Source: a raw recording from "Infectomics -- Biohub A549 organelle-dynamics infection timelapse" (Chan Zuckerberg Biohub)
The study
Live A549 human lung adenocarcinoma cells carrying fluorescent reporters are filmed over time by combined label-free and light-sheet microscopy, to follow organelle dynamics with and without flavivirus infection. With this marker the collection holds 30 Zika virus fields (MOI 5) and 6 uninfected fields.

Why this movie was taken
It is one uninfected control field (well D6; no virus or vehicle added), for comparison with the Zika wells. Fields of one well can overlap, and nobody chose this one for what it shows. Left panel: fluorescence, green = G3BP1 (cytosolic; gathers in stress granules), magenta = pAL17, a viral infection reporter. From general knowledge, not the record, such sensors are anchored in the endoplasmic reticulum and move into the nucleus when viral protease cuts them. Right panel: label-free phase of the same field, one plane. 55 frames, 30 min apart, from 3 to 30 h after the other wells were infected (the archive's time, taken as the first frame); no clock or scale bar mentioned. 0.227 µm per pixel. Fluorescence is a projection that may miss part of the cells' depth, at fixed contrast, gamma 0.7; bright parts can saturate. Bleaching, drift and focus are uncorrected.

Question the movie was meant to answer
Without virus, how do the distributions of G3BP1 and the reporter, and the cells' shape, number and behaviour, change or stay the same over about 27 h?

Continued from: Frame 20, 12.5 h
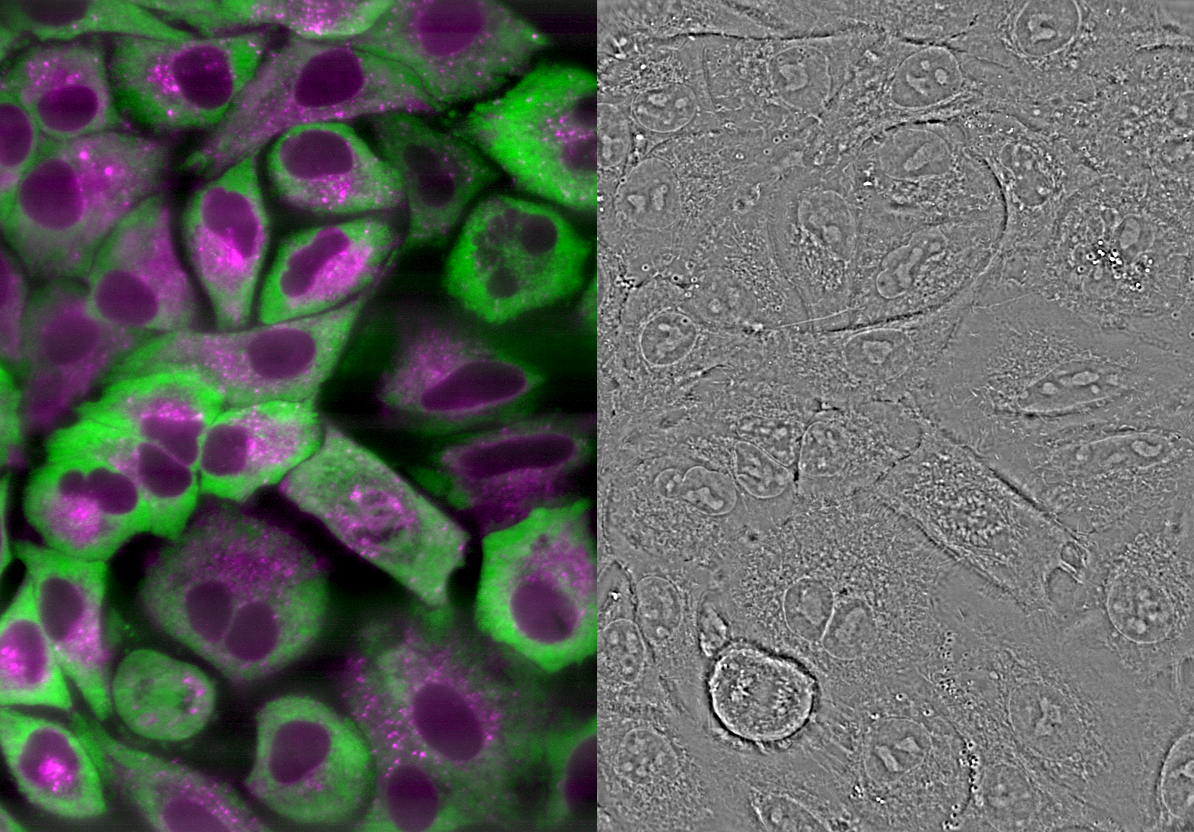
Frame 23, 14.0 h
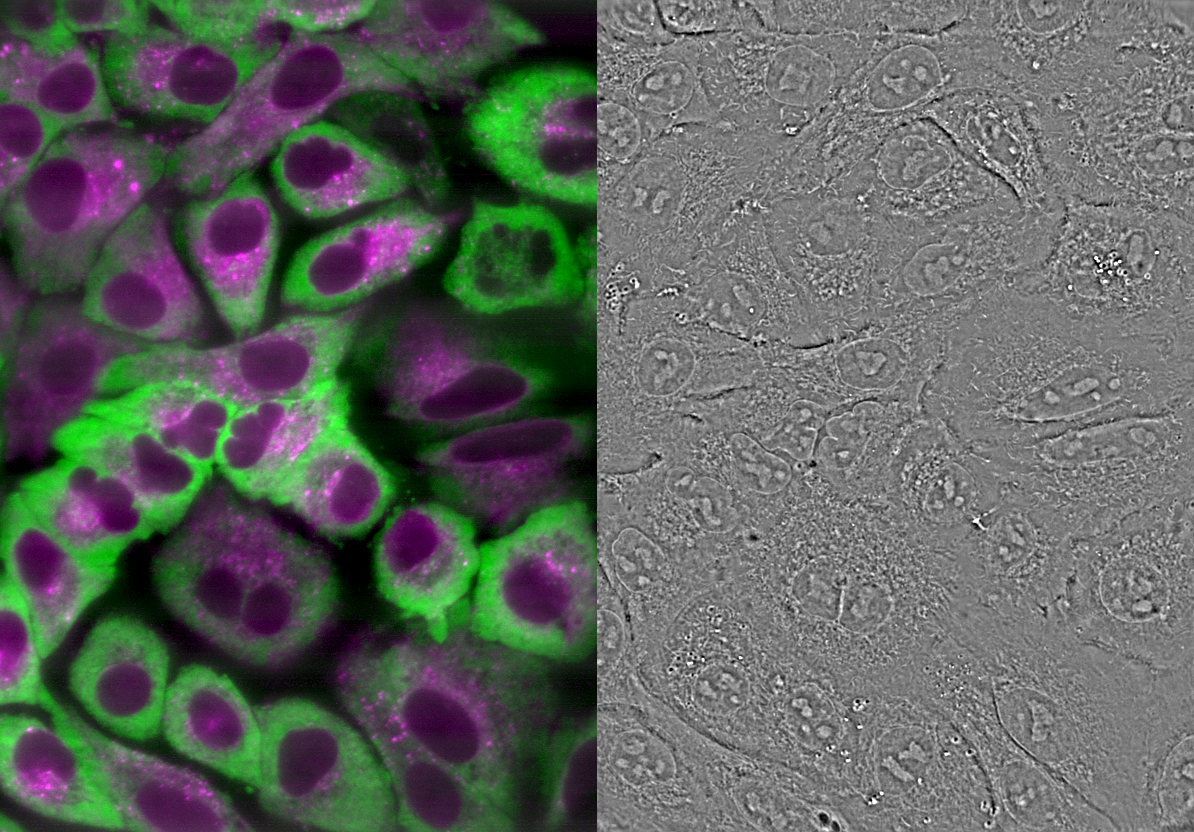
Both mitotic cells finish dividing, while the binucleate neighbour stays in interphase. The round lower-left cell already has two flattening daughters with re-formed nuclei at 13.0 h. The elongated cell below the slit is then two small bodies joined at a narrow neck, reporter massed around dark areas that are probably chromatin. By 13.5 h both have nuclei and are spreading, and by 14.0 h their G3BP1 is bright, without granules. G3BP1 beads outside the new daughters again fit retraction fibres or shed fragments.

One lower-left daughter keeps a reporter focus over its nucleus that shrinks and dims from 13.0 to 14.0 h. It is probably membrane trapped at envelope reassembly, or lying above or below the nucleus; cleaved reporter should instead spread through the nucleus and build up.

Daughters of the bright pair develop lobed nuclei beside reporter clusters without entering mitosis, so the cleft looks more like ordinary perinuclear crowding and predicts division less well than I suggested.

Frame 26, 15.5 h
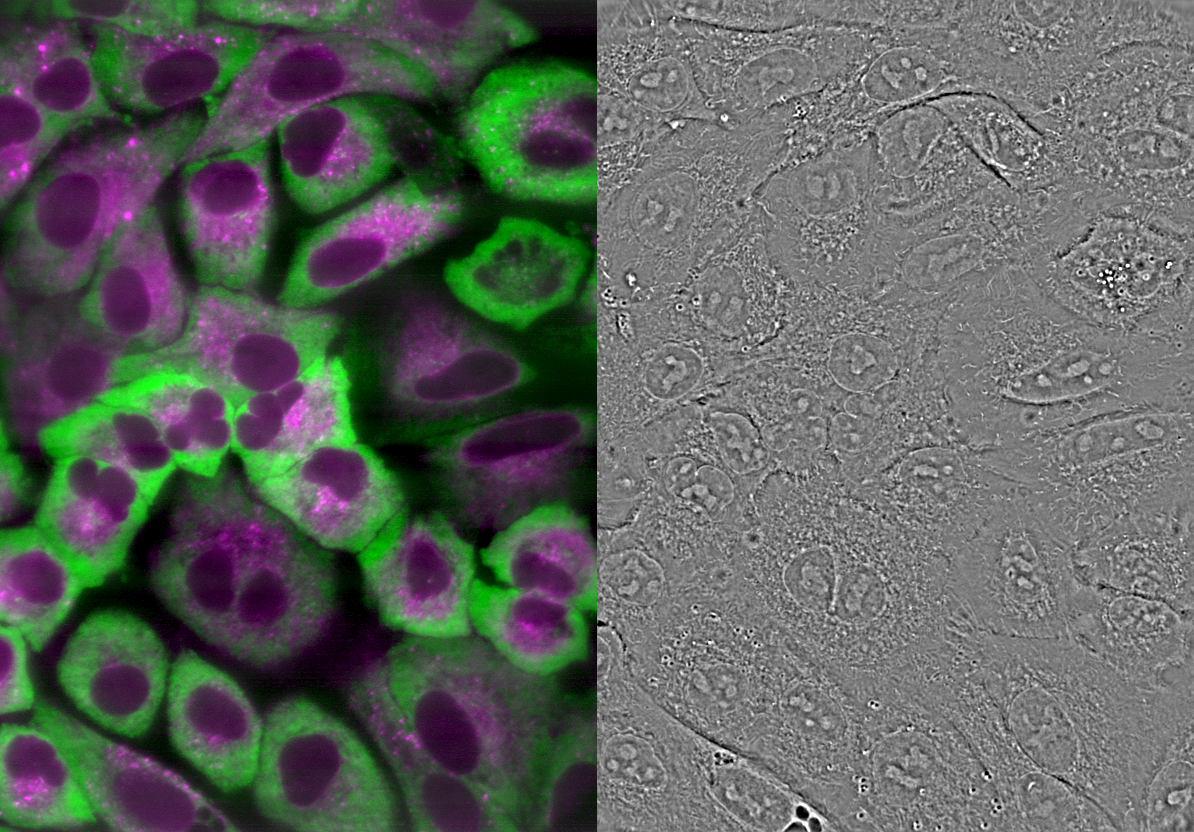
Another division runs its course, and it separates the two sensors clearly. The bright cell at the right edge has a defined nucleus at 14.0 h, but by 14.5 h its outline is blurring beneath reporter puncta. By 15.0 h the cell is rounded, and G3BP1 fills a central zone crossed by darker bands, probably separating chromosome sets in anaphase. The reporter flanks this zone and is largely missing from it, as expected if soluble G3BP1 permeates the spindle while ER membrane is excluded. By 15.5 h two daughters with re-formed nuclei are spreading. They lie across the flanks' axis, so here the reporter sits beside the spindle rather than at its poles, as I had suggested for an earlier mitosis.

The daughters below the former slit spread until they touch. The lower-left nuclear reporter focus is no longer distinct, which favours transiently trapped or overlying membrane. The vesicle-rich cell bears a fringe of G3BP1 beads at 15.0 h, gone by 15.5 h, fitting blebs or small protrusions. The binucleate cell stays in interphase, and no clear stress granules appear.

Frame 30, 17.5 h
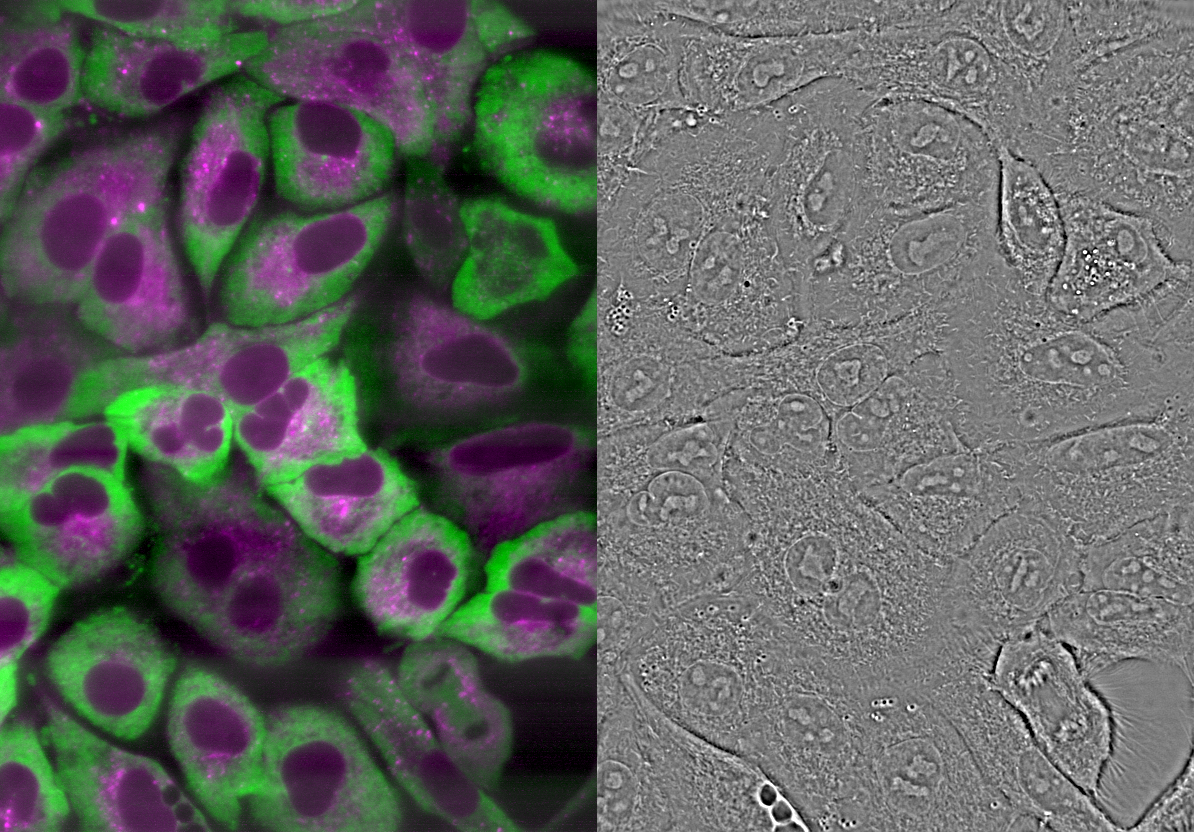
Another cell goes from an intact nucleus to anaphase within about 30 minutes, and it repeats the sensor split seen in the right-edge mitosis. The large lower-right cell still has a nucleus, notched by reporter, at 17.0 h. By 17.5 h it has contracted, exposing a fan of retraction fibres, and phase shows two separated chromosome plates. G3BP1 fills the zone between the plates and the reporter lies alongside, fitting soluble protein entering the spindle while membrane stays out. Its abutting neighbour keeps an interphase nucleus.

Reporter-filled nuclear indentations in two cells above the former gap peak around 16.5 h, then relax to smooth outlines without mitosis, so they are reversible and weak predictors of division.

The weakly labelled spindle cell migrates down to meet the vesicle-rich cell again. It is the smaller of the two vesicle-filled neighbours seen at 3.0 h, and its G3BP1 has since faded to roughly a third or less while the larger one stays bright. Loss of sensor or a rise out of the imaged depth could explain this; bleaching alone would have dimmed both. The vesicle-rich cell's G3BP1-poor rosette becomes less distinct. The right-edge daughters keep spreading. G3BP1 specks beside the lower-left bright cell lie outside its body, probably shed fragments or fibres. No stress granules or reporter-filled nuclei appear.

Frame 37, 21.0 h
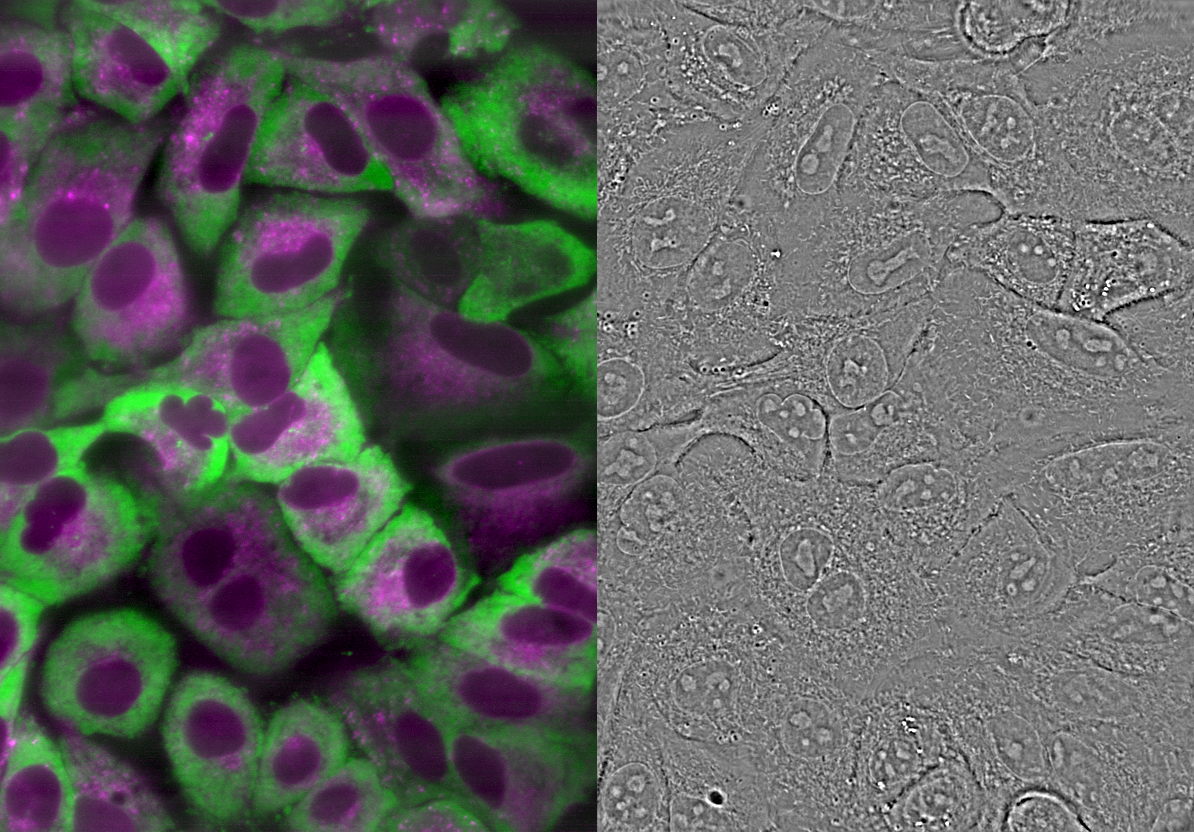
The control layer keeps cycling. The lower-right anaphase cell has two daughters with re-formed nuclei by 18.0 h, and they spread back over the space its retraction exposed. A large cell near the lower edge has an interphase nucleus at 19.0 h, is rounded with weak G3BP1 by 20.0 h, and blebs vigorously at 20.5 h. By 21.0 h two compact daughters with re-formed nuclei replace it, so this blebbing was mitotic, not apoptotic. Its G3BP1-filled blebs disappear as the daughters settle, which supports reading such marginal specks as protrusions rather than stress granules. Cells at the upper and lower edges are rounded too, but their fate is unresolved.

The binucleate cell stays in interphase. From about 18.5 h a blunt, phase-edged lobe lies between it and its bright neighbours, nearly free of both sensors. It is probably a thin, ER-poor lamella of this cell wedging in, although a small opening between cells is possible.

Nuclear lobes in the bright pair's daughters keep reshaping without mitosis. No stress granules or reporter-filled nuclei appear.

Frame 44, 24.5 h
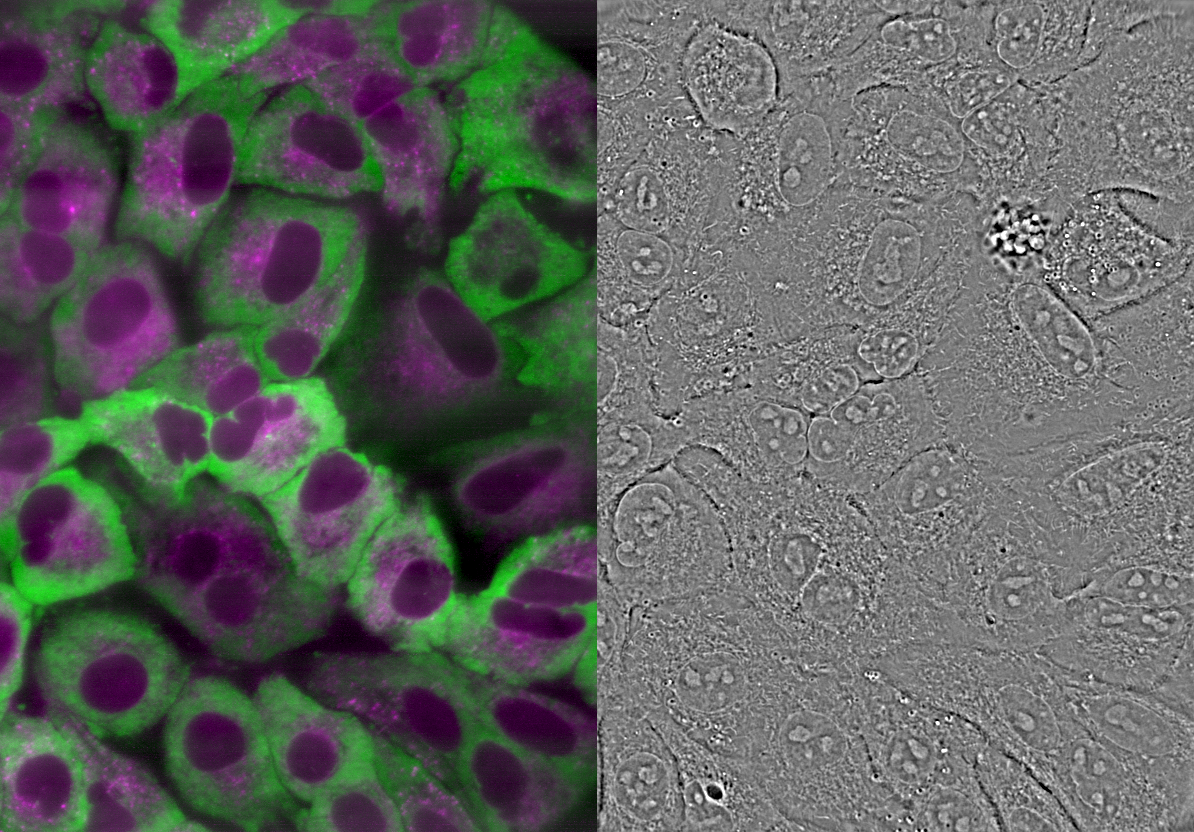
The control layer loses a cell, the first clear death, just after a second burst of division. The weakly labelled cell that had joined the vesicle-rich one still has cytoplasm and a nucleus at 23.5 h. By 24.0 h it is a cluster of refractile blebs, and at 24.5 h no daughters have emerged, so apoptosis fits better than mitotic blebbing. This was the small vesicle-filled cell of the first frame, and its G3BP1 had faded to a fraction of its starting level by about 15 h, so it was already unlike its neighbours many hours before death. Its dim sensors showed no granules or nuclear filling first; the cause is unknown, and one death shows that uninfected fields have some background loss.

Three cells in interphase at 22.0 h are all rounded at 22.5 h and are pairs of compact daughters by 23.0 h: the cell above the bright pair, one near the upper edge and a large one at the left. The first pair's clustered reporter disperses as they flatten, one stretching along its upper neighbour; the other daughters also respread with re-formed nuclei.

In the vesicle-rich cell, distinct G3BP1-free lobes return, one holding a nucleolus in phase, which favours a lobed nucleus moving through the imaged depth. G3BP1 stays mostly diffuse elsewhere. The bright pair's daughters carry a few tiny G3BP1 specks among perinuclear reporter, too sparse to call a stress response. No nucleus fills with reporter.

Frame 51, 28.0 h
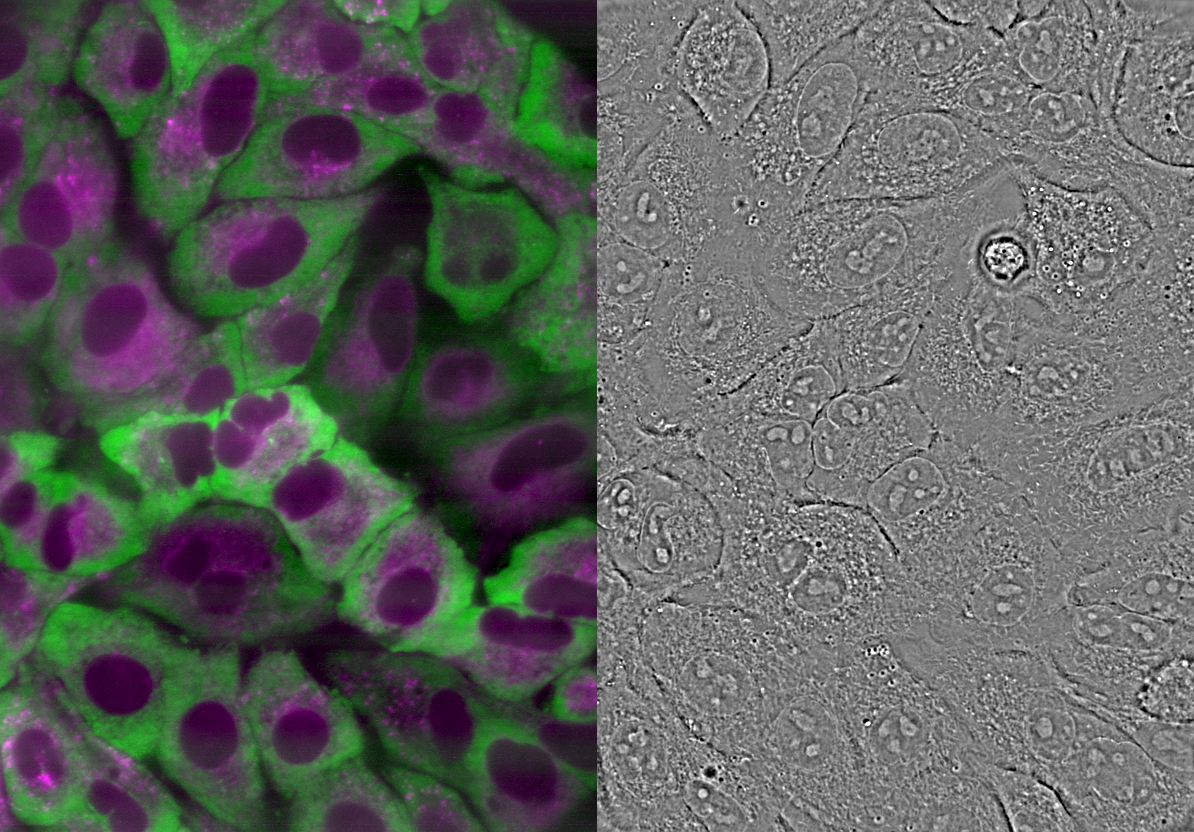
The layer keeps renewing itself while the dead cell condenses but is not cleared. The lower-left bright cell and the large, weakly labelled cell below the corpse are in interphase at 26.0 h and in metaphase at 27.0 h: G3BP1 outlines a narrow dark chromosome plate, and the reporter surrounds a wider clear zone, probably the membrane-free spindle. By 27.5 h each is two daughters with re-formed nuclei, which flatten further by 28.0 h. A reporter band over one new nucleus probably marks trapped or overlying membrane.

The very large bright cell at the upper right edge also rounds at 26.5 h, blebs at 27.0 h and respreads by 27.5 h. An overlapping field of the same well shows it whole: it held two nuclei beforehand, and at 27.5 to 28.0 h a cleft divides it, so having two nuclei does not by itself block mitosis. At the lower right edge, the small blebbing body at 28.0 h is one daughter of another division whose sister lies just out of view.

The blebbed cell compacts into one refractile body by 25.0 h and never respreads, strengthening the apoptosis reading. It stays beside the vesicle-rich cell without clear engulfment, while a gap opens nearby as neighbours shift.

The central binucleate cell stays in interphase. Dim G3BP1 in the neighbouring lobe favours a thin lamella over an opening. Tiny specks persist in the bright pair's daughters, but no widespread stress granules or sustained nuclear reporter filling appear.

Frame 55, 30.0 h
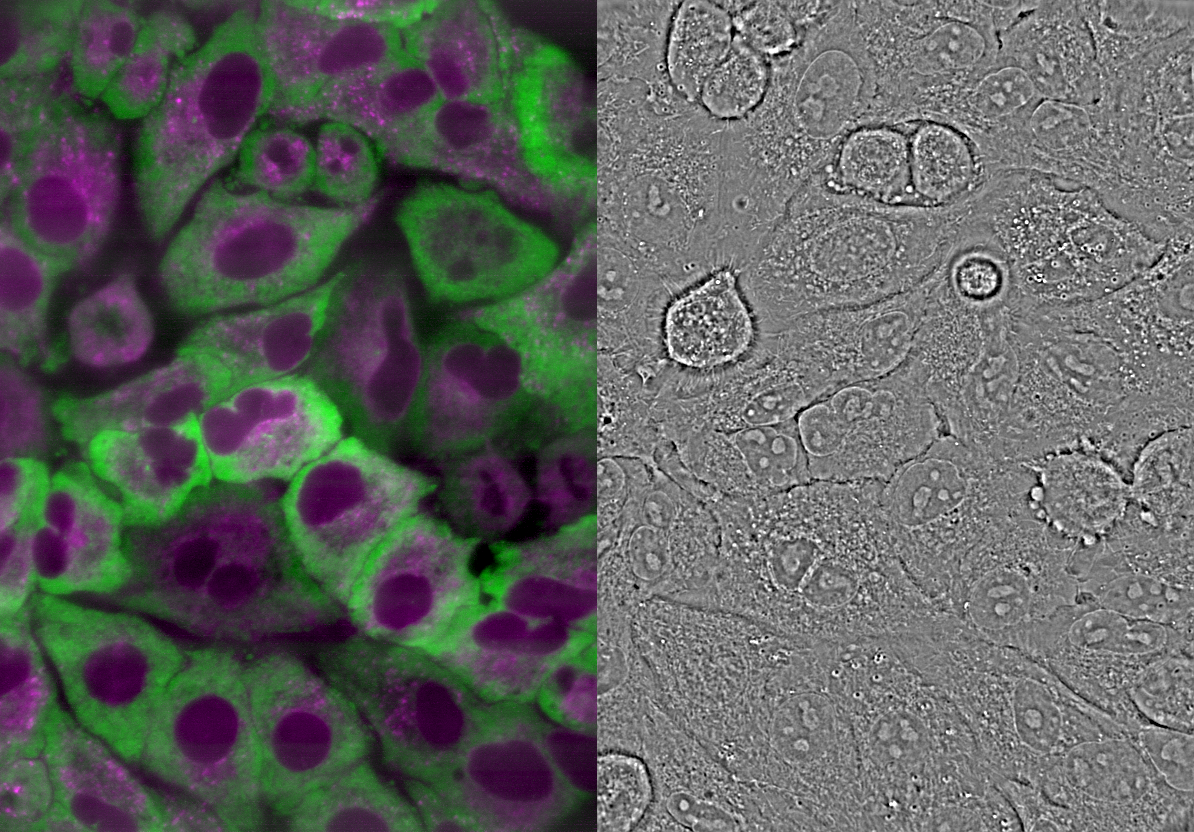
The uninfected layer ends still dividing, with three cells reaching cytokinesis or beyond and two more entering mitosis. The upper-left cell rounds by 29.0 h, blebs at 29.5 h and forms daughters by 30.0 h. Above the former gap, a reporter-notched nucleus at 29.0 h gives way to a round cell, then two daughters with reporter crowded around re-forming nuclei. The large right-hand cell retracts at 29.5 h, exposing fibres, and by 30.0 h a narrow bridge joins two blebbing daughters. The reporter-rich cell left of centre is round at 30.0 h, its reporter ringing a G3BP1-containing centre, probably the spindle region with membrane excluded. A cell in the lower-left corner still has a nucleus at 29.5 h and is rounded without one at 30.0 h.

The large upper-right cell probably fails to divide: in the overlapping field its cleft disappears between 28.5 and 29.0 h, leaving one outline around several nuclei, as expected if cytokinesis regresses. The corpse remains compact and uncleared, and the central binucleate cell stays in interphase.

Across about 27 h, then, division, motility and crowding repeatedly redistribute both sensors, but G3BP1 stays mainly diffuse, without clear stress granules, and no interphase nucleus shows sustained reporter filling. Mitotic mixing and brief perinuclear clustering are therefore baseline behaviours to discount in Zika wells.

